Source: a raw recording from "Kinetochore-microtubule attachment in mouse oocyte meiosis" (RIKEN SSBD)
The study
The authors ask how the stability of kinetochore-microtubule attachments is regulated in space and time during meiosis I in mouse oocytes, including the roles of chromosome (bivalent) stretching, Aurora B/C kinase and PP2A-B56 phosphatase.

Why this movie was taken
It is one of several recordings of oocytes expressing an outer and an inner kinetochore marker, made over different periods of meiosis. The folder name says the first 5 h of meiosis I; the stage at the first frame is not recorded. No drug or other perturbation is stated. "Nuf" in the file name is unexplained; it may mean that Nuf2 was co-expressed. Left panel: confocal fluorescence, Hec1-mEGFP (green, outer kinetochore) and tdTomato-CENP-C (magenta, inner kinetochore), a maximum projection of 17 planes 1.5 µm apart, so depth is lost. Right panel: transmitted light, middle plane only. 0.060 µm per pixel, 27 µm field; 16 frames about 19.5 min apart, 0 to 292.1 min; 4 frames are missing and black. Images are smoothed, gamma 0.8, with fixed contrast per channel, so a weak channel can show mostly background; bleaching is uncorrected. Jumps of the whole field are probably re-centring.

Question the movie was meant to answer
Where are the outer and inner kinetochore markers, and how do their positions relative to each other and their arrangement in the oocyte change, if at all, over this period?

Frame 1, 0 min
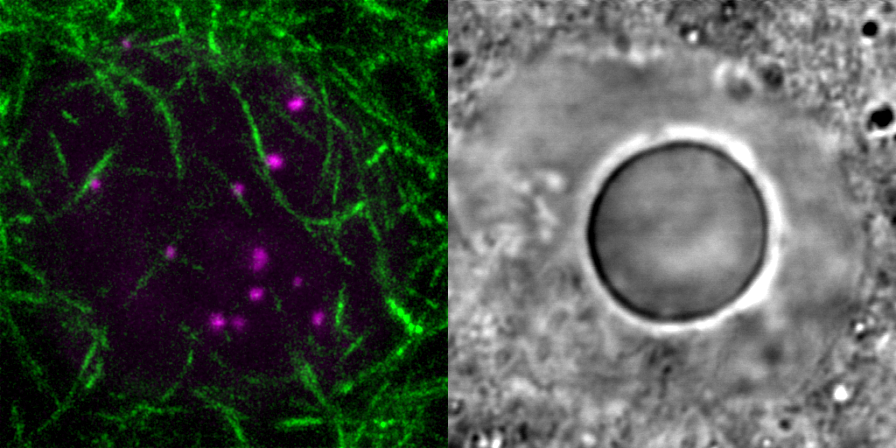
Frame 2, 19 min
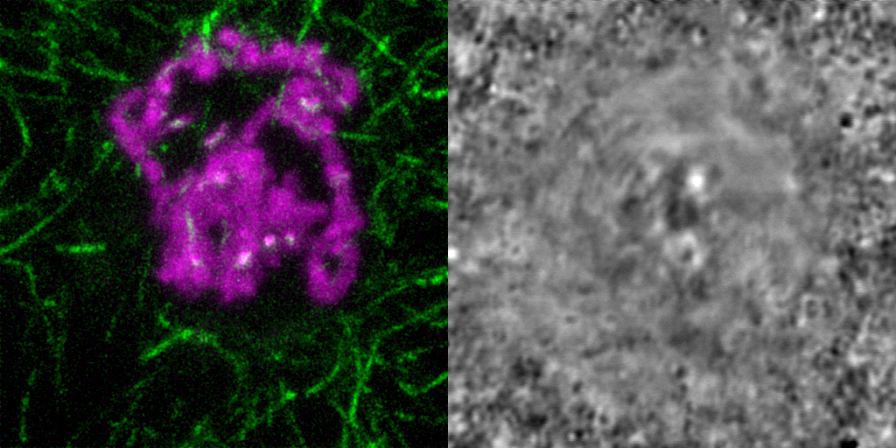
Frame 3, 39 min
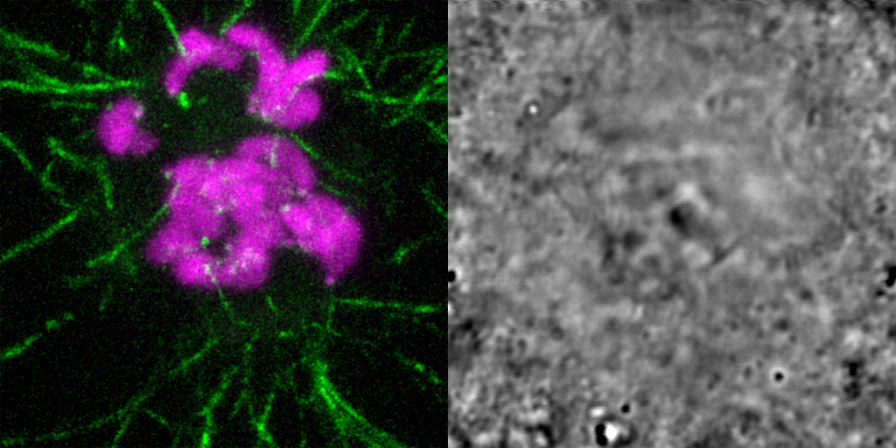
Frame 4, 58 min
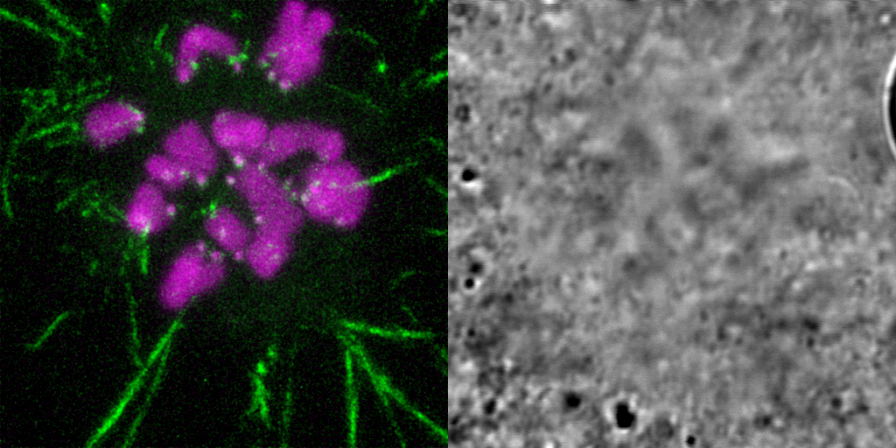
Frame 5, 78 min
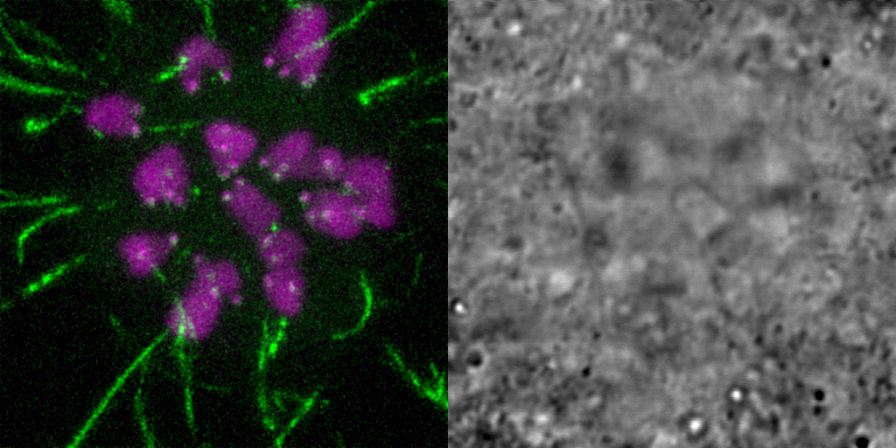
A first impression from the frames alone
CENP-C coats whole chromosomes at meiotic entry, then leaves the arms while kinetochore foci persist. At 0 min nuclear CENP-C is a weak haze plus about a dozen foci, and no arm coat is visible although nuclear CENP-C can reach the chromatin. By 19 min it covers whole chromosomes, it is stronger at 39 min, and between 78 and 175 min it falls about fourfold on the arms while foci stay almost as bright. Excess protein alone does not explain both steps: binding seems to switch on at nuclear breakdown and reverse while the cell is still in meiosis I, with Cdk1 activity presumably still rising. This suggests a transient change in chromatin affinity (guess: kinase/phosphatase state, condensation, or competition by another centromere or chromatin protein). The source is also open: the pre-breakdown nucleus looks too weak to supply the coat, so a large dilute cytoplasmic pool may load. The release itself falls mostly in the missing frames.

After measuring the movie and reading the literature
Tagged CENP-C briefly coats meiotic chromosomes
In all four mouse egg cells filmed early in meiosis, an added fluorescent copy of a centromere protein covered whole chromosomes and then faded from the arms over about three hours while centromere dots stayed; the cause is untested, and spare protein draining into the cytoplasm is the simplest guess.

The cause is untested. No dose series, photobleaching recovery, endogenous stain or inhibitor accompanies these movies, so what follows separates a solid observation from an inferred account.

Seen. Before breakdown, tagged CENP-C sits in centromere clusters inside a dim nuclear haze, with the nucleolus intact. In 3 of 3 oocytes with such a frame there is no bright arm coat, and the coat appears next. In 4 of 4 early-meiosis oocytes it then fades 5.7-8.1-fold while centromere dots persist. In L13 arms go from 0.58 at 39 min to 0.31 at 78, 0.126 at 175 and 0.072 at 292, with foci 0.20 to 0.28. L15 shows the main drop without missing frames. One 5 h and one MII oocyte have little coat.

Could imaging make this? Maximum projection and overlap inflate the crowded peak, yet isolated bivalents still fall about 4-fold (2-4 per frame). In the 5 h oocyte, bleaching lowers arms and foci together at a constant ratio, whereas that ratio falls 7-11-fold here. This control is one oocyte with a different z-step; the MII movie does not support it, because its mask failed.

Against a tidy reading: L24 holds steady from 39 to 58 min before falling; L15 foci rise to 0.38 and drop to 0.25; half-times spread from 49 to 89 min; early foci are hard to measure over a bright coat.

Corrections to the first reader: the fall is gradual, about 2.5-fold between 78 and 175 min; GV chromatin is weakly decorated already; and the nucleus is not clearly too weak a source. In L13 the haze integrates to 116-273 units against 68-210 for the coat, using assumed volumes; L19's haze is dimmer, leaving its supply open.

Inferred. Spare expressed protein loads from the nucleus onto condensing chromatin, then leaves weak arm sites as the free pool dilutes into the cytoplasm, about 65% likely. Some gain in binding at breakdown is needed. Regulated release and degradation remain possible.

Nearest opened work: mNeonGreen-CENP-C in mouse oocytes, reported at kinetochores (PMC13679647), and reduced CENP-C mobility in mitosis (PMC8942963). What remains is the arm time course of this reporter in four oocytes. The source paper could not be opened; Figure S2A,B may show it. The practical lesson is caution: in the first hours an expressed CENP-C signal is not purely centromeric. Endogenous staining and a dose series would settle the rest.

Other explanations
1. Regulated loss of chromatin affinity during meiosis I. For: L24 plateau before the fall; cell-to-cell half-times differ. Against: no abrupt switch seen and dilution suffices. Not excluded, about 17%.
2. Loading mainly from a dilute cytoplasmic pool. For: a pool below black level could be large; L19 haze is dim. Against: L13 haze suffices within about twofold. About 10%.
3. Bleaching as the cause. Control: in the one 5 h oocyte, bleaching lowers arms and foci both about 1.9-fold at a constant ratio (0.27 to 0.26), while ratios here fall 7-11-fold. Limits: n=1, different z-step, laser settings unknown, and MII L7 does not support it (unreliable mask). Contribution about 12% if settings equal. Under 3% as the cause.
4. Overlap, compaction or focus. Isolated bivalents still fall about 4-fold (n=2-4 per frame). Under 3%.
5. A native CENP-C behaviour rather than a reporter effect (could coexist with 1 or the main account). Untested; passages of PMC13679647 read report CENP-C at kinetochores or centromeres but not the first hour. About 5%.
6. Degradation of the non-centromeric fraction. Untestable without whole-cell fluorescence; could share in the decline.

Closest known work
Nearest opened: PMC13679647: mNeonGreen-CENP-C mRNA in mouse oocytes, filmed through meiosis I, localised to kinetochores. Same kind of probe and cell; the passages read give no arm coat or time course; its videos could not be viewed. What is left as new is only the arm rise-and-fall time course of an expressed tdTomato reporter in these four oocytes.
PMC8942963 (opened): DT40 FRAP, CENP-C mobile in interphase and less so in mitosis; cites CDK1 phosphorylation aiding CENP-A nucleosome binding (Watanabe 2019, not opened). Centromeres only.
PMC10721191 (opened): Drosophila oocytes; CENP-C dynamic in prophase; ectopic CID brings CENP-C to general chromatin. Different cause.
PMC5472775 (opened): CENP-C arginine anchor for the H2A-H2B acidic patch, a plausible basis for weak arm binding (inference). No arms.
PMC4236741 (abstract only): CENP-C mislocalised when CENP-A is overexpressed.
No paper plotting arm CENP-C over oocyte meiosis I was found in 10 searches of the open part of PMC.

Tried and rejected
Fixed-threshold masks biased late frames upward; replaced by a relative threshold. Bleaching, clipping and overlap rejected as sole causes. GV-stage mask values are haze, not arms. L19 frame 2 foci median (0.046) is unreliable because haze maxima were counted as foci. The first reader's 'nucleus too weak' argument was tested and not supported in L13, and is open in L19. Slight rise of field background outside chromosomes (0.0036 to 0.0064) was not used as evidence of dilution: clipped and field-dependent. MII L7 ratio not used.

